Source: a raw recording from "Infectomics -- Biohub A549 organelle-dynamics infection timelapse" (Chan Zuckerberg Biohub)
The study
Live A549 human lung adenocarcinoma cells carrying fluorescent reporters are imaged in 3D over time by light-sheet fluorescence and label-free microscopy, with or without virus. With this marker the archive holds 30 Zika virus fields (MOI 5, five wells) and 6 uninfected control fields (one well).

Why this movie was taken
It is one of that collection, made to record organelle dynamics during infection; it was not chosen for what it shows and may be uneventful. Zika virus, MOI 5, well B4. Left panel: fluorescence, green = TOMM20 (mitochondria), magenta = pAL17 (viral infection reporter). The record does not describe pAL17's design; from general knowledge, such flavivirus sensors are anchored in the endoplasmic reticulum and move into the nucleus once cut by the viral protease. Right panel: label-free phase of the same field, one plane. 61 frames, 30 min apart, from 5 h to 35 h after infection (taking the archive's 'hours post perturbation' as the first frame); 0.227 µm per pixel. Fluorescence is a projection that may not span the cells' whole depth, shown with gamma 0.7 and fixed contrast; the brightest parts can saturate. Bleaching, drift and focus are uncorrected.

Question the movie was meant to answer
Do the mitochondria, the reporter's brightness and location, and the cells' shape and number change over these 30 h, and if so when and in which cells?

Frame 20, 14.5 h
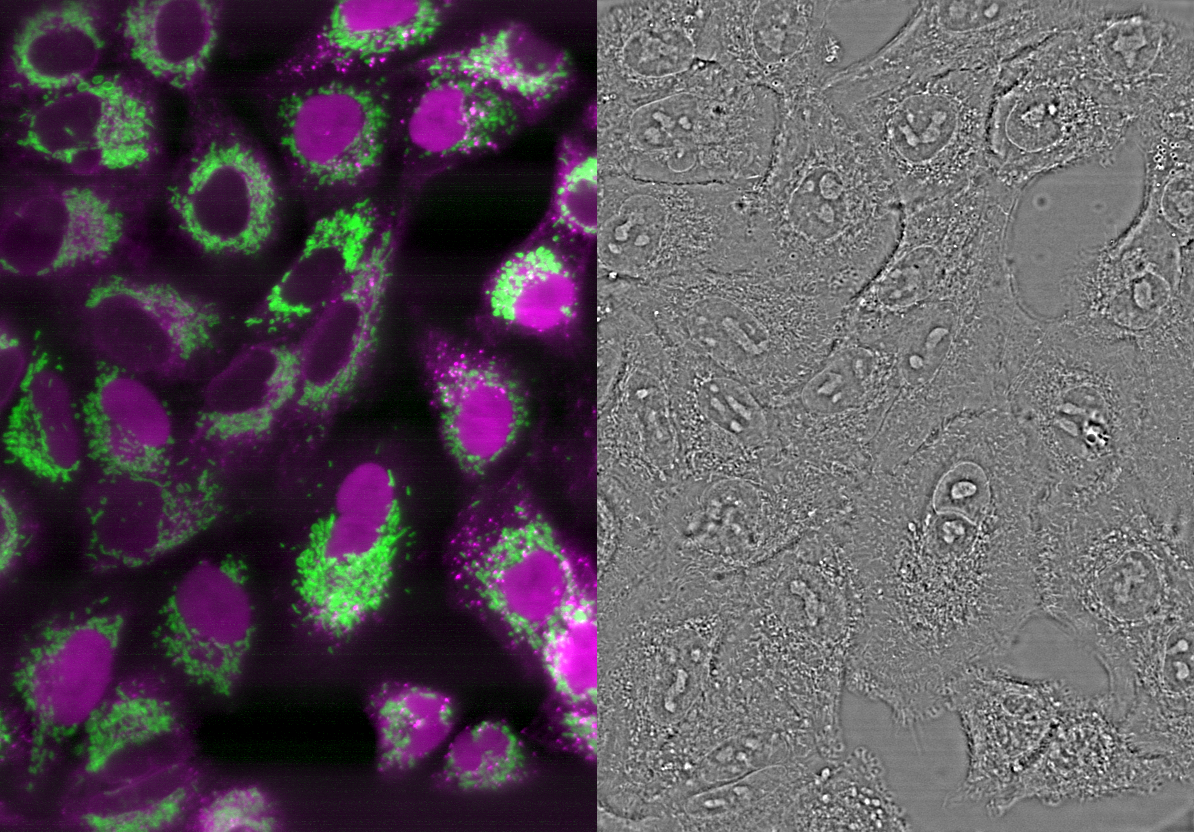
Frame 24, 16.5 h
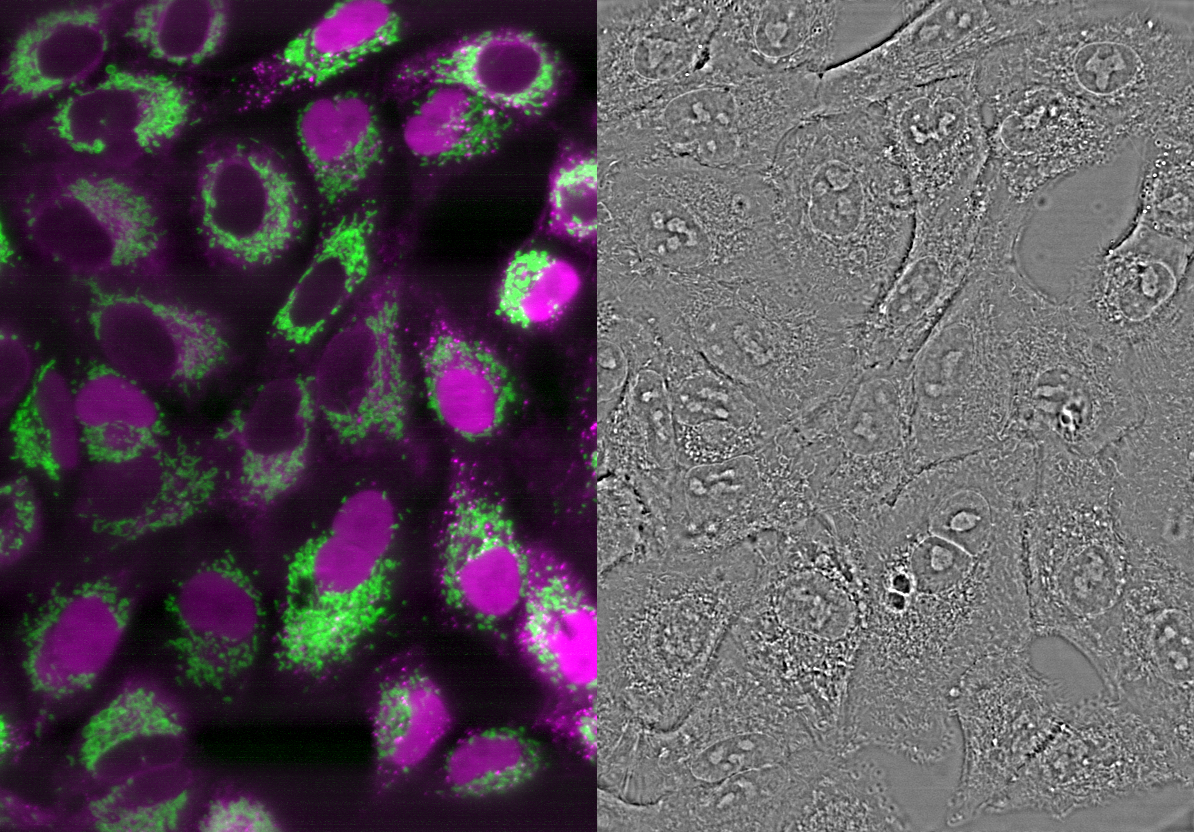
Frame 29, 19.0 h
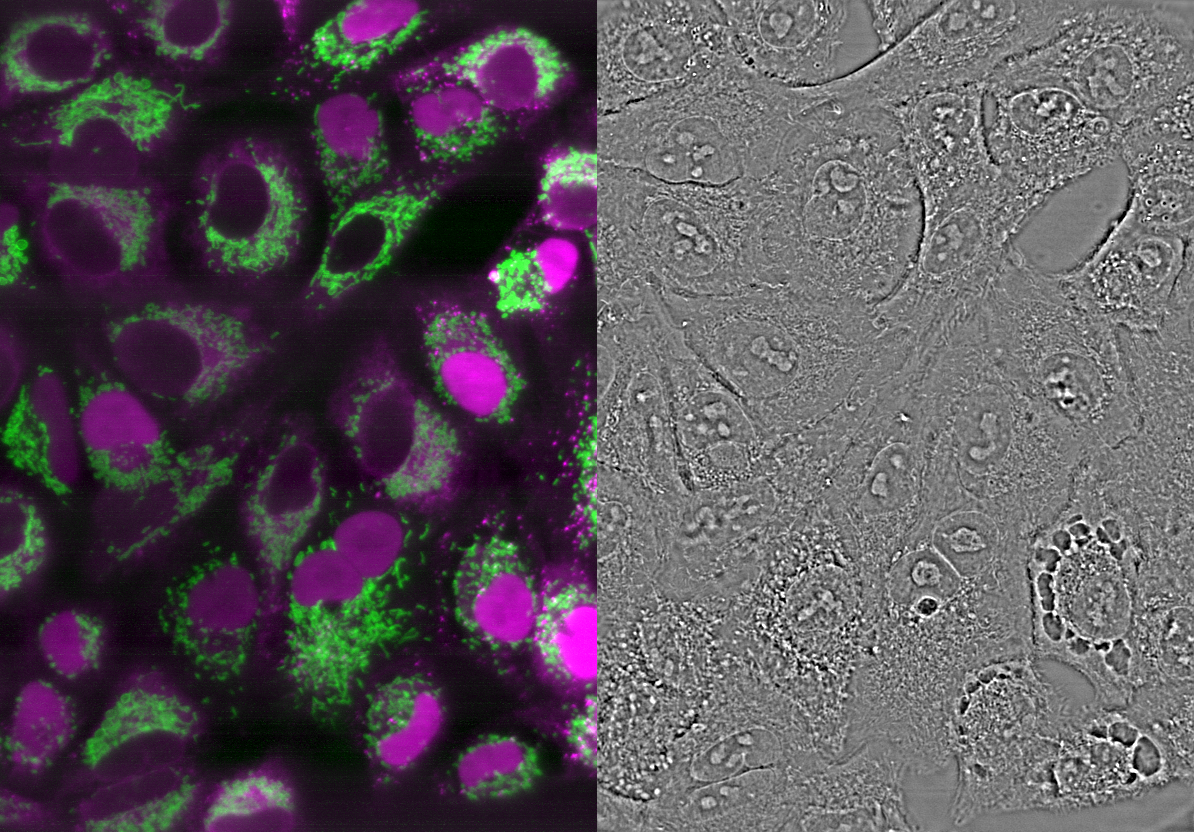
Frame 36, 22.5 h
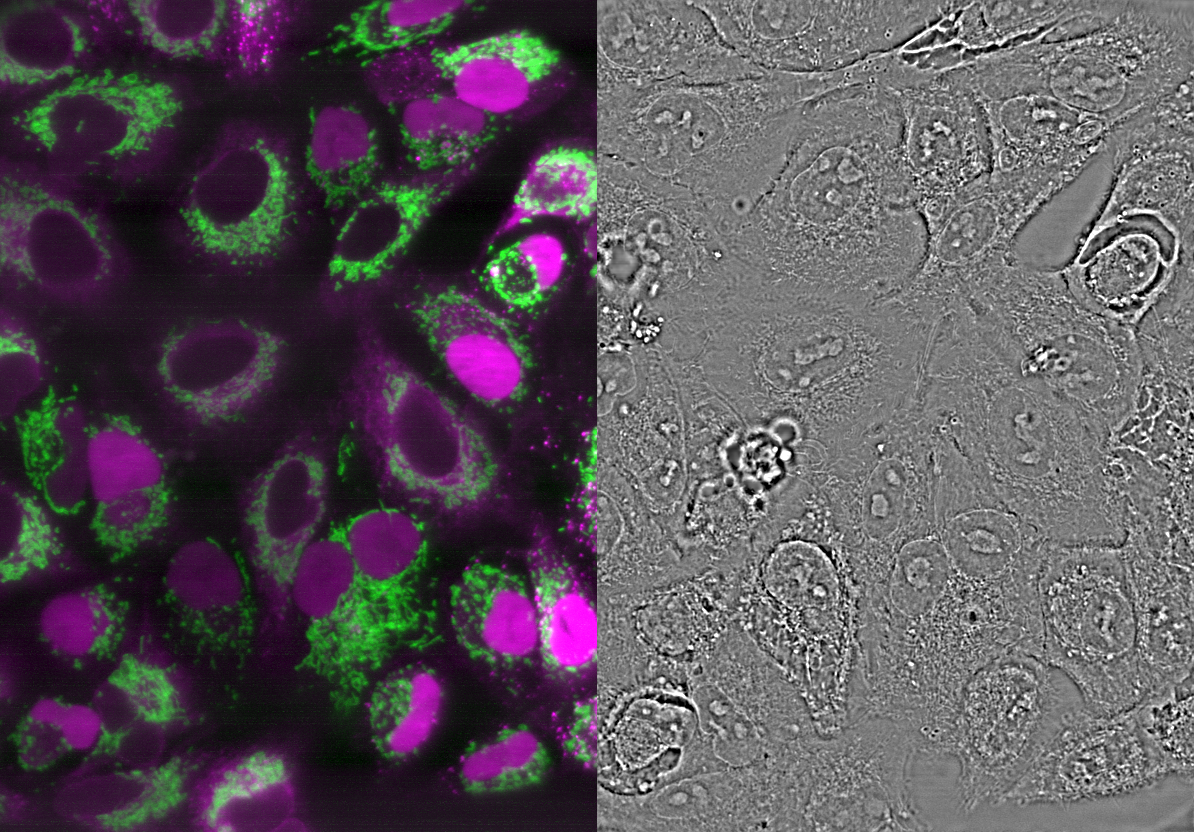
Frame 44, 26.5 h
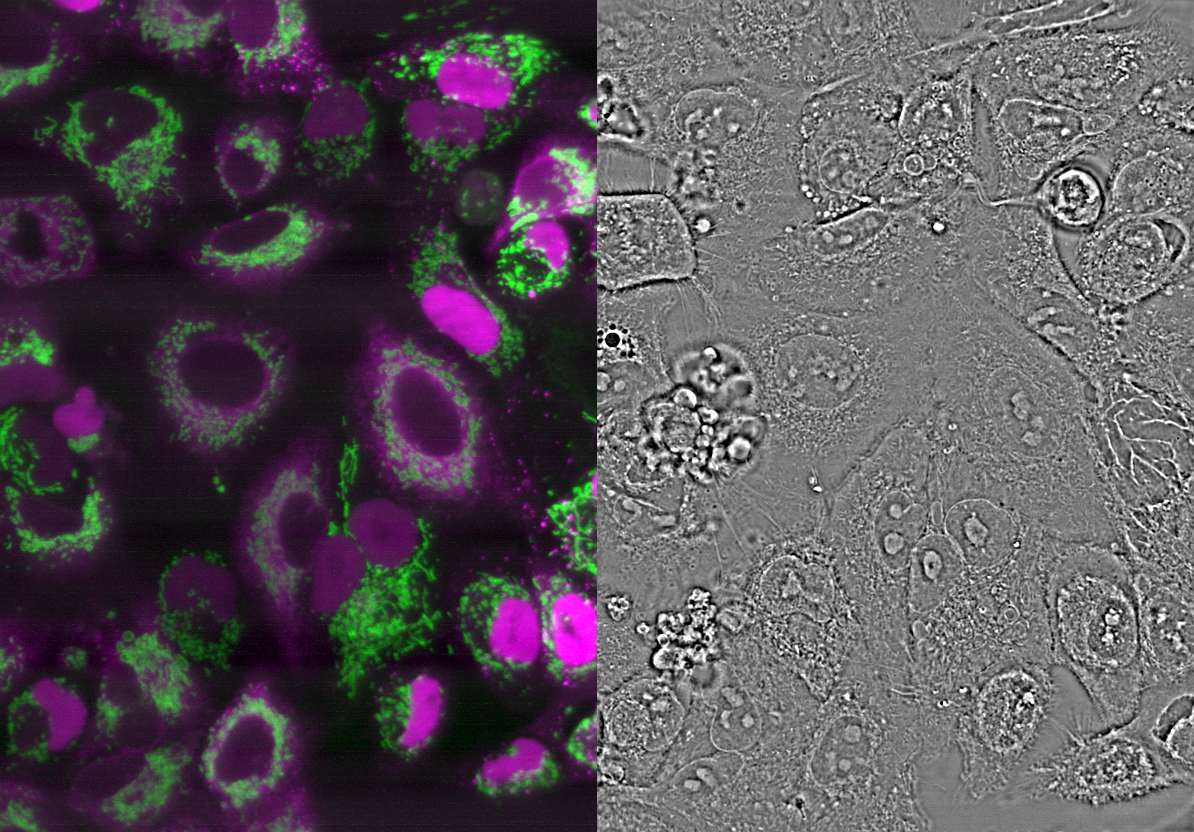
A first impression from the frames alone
Rings of large peripheral vacuoles form and mostly clear within hours, long before death. Seen: from 17.5 h phase-lucent compartments line the outer margin of three reporter-positive cells. They form an almost complete scalloped ring by 19-20 h and are mostly gone by 21-22 h. The lower-left daughter starts its own episode at about 21.5 h. Mitochondria stay inside the ring, and death comes hours later. Established: Zika has been linked elsewhere to ER-derived vacuoles that end in paraptosis-like death. Inference: a peripheral, reversible ring fits macropinosomes, swollen endosomes or fluid-filled clefts at the cell border better than terminal ER vacuolation. It could be a transient stage after protease activation.

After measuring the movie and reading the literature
Infected cells grow, then lose, vacuole rings
In one field of Zika-exposed lung cells, three cells grew rings or arcs of fluid-looking bubbles outside their mitochondria and lost them within a few hours, and at least two of the three collapsed only about nine hours later.

What could not be tested comes first. No ER, endosome or fluid marker exists here, the 3D stack is not available, and all controls are one well. Membrane origin and viral cause are therefore open.

Within that limit, the main event is real. Three cells of one Zika field develop phase-dark, bright-rimmed compartments around their organelle-rich centres at 17.5-20 h. One forms a nearly complete ring, the other two partial arcs. In all 3 of 3 the measured dark area rises and falls back within 2.5-5 h, in the clearest from 2 to 86 and down to 12 µm². Two of the three are sisters. Later the fixed windows rise again, in one to its former peak; neighbours enter them, but recurrence after frame 40 is not excluded. All three cells are intact at frame 50 and two have collapsed by frame 53, about 9 h after clearance. The fourth cell named by the first reader shows mostly clefts.

Peripheral compartments occur in 3 of 3 other Zika movies, and growth and loss were followed by eye in one cell in each of two. No ring was seen in 2 control movies, which is supportive only.

Are the spaces inside cells? In one B2 cell the reporter abruptly filled the cytoplasm and outlined the cell around its vacuoles. The signal was dimmer over vacuoles in 15 of 17 readings in frames 43-45, but 2 of 17 were not, the next frame split one to one, and thickness was not controlled. True gaps with strands occur beside the same cell. I put intracellular at about 70%.

Could the processing have made this? Phase is a single plane, not a projection, so it cannot create rings by overlap, but its filtering makes small gaps and vacuoles look alike, and loss of a vacuole could be movement out of the plane. The fluorescence projection can place reporter above or below a vacuole and weakens the dimming test.

The link to the reporter is loose. In the clearest cell vacuoles follow a nuclear plateau by about 2 h; the other two show no common interval, and the very bright cell touching it shows no ring.

Zika vacuolation ending in paraptosis-like death is known (PMC6971992), and transient viral vacuolation is known for BK polyomavirus (PMC11581322). What may be new is a peripheral episode that clears before death; Monel 2017 could not be opened, so even that is provisional. Macropinosomes or swollen endosomes, the first reader's choice, are plausible but untested.

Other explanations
1. Clefts or surface pockets between cells, bridged by strands: about 22%. FOR: septate gaps beside contracting cells occur in the same movies; the late long chambers in B2 and A4 and the lower-left crescents look like this. AGAINST: separate round spots first appear inside a border; the B2 outline surrounds them, one cell.
2. Focus or one-plane artefact: about 8%. Clearance could be vacuoles leaving the plane. AGAINST: nuclei stay sharp and shrinkage is gradual in three cells. Not excluded without the stack.
On membrane and cause, independent of the above:
3. ER vacuolation of the kind already linked to Zika. FOR: established for this virus. AGAINST only the simple, straight-to-death version: two cells collapsed about 9 h after clearance. ER origin with clearance remains open.
4. Culture or light stress, not virus: about 15%. FOR: one control well only, and controls contain small scattered vacuoles. AGAINST: no rings in 2 control movies.
5. Response to neighbouring cells or their debris. FOR: A, B and C are neighbours and start within 1.5 h. Not tested.

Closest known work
Nearest opened:
- PMC6971992 (review), passages read: extensive ER-derived vacuoles in Zika-infected cells, seen by time-lapse and EM, ending in paraptosis-like death. Same: virus, large vacuoles. Differs: no peripheral rings or clearance in the passages read.
- PMC11581322, passages read: BK polyomavirus, transient endolysosomal vacuoles, little effect on death. Same: virus-linked and transient. Differs: another virus and cell, caused by massive uptake.
- PMC7508361, passages read: Zika-infected myoblasts, strong vacuolization at 48 h by EM. Differs: fixed cells, no fates.
Not opened:
- PMC5470047 (Monel 2017), the key Zika vacuole paper: not in the open collection. It may already show peripheral or reversible vacuoles.
- Abstracts only: PMC9640912, PMC7697661, PMC9267113.
Left as possibly new: the peripheral ring and its clearance hours before collapse, in a few cells.

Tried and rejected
An automatic compartment detector and clustering caught the known main-movie rings for only 2 frames each, and also marked debris, borders and, in one control, a rounded cell. Its counts are not used as vacuole counts. They did not all point one way: A4 already gave 18-24 hits in frames 1-11, before any ring was noted, and a control peaked at 15. Phase grey level cannot separate vacuole from cleft, because the phase is high-pass filtered. No fraction of ringed cells among reporter-positive cells and no timing statistic were obtained. A3 and two other controls were not opened (limit of five).

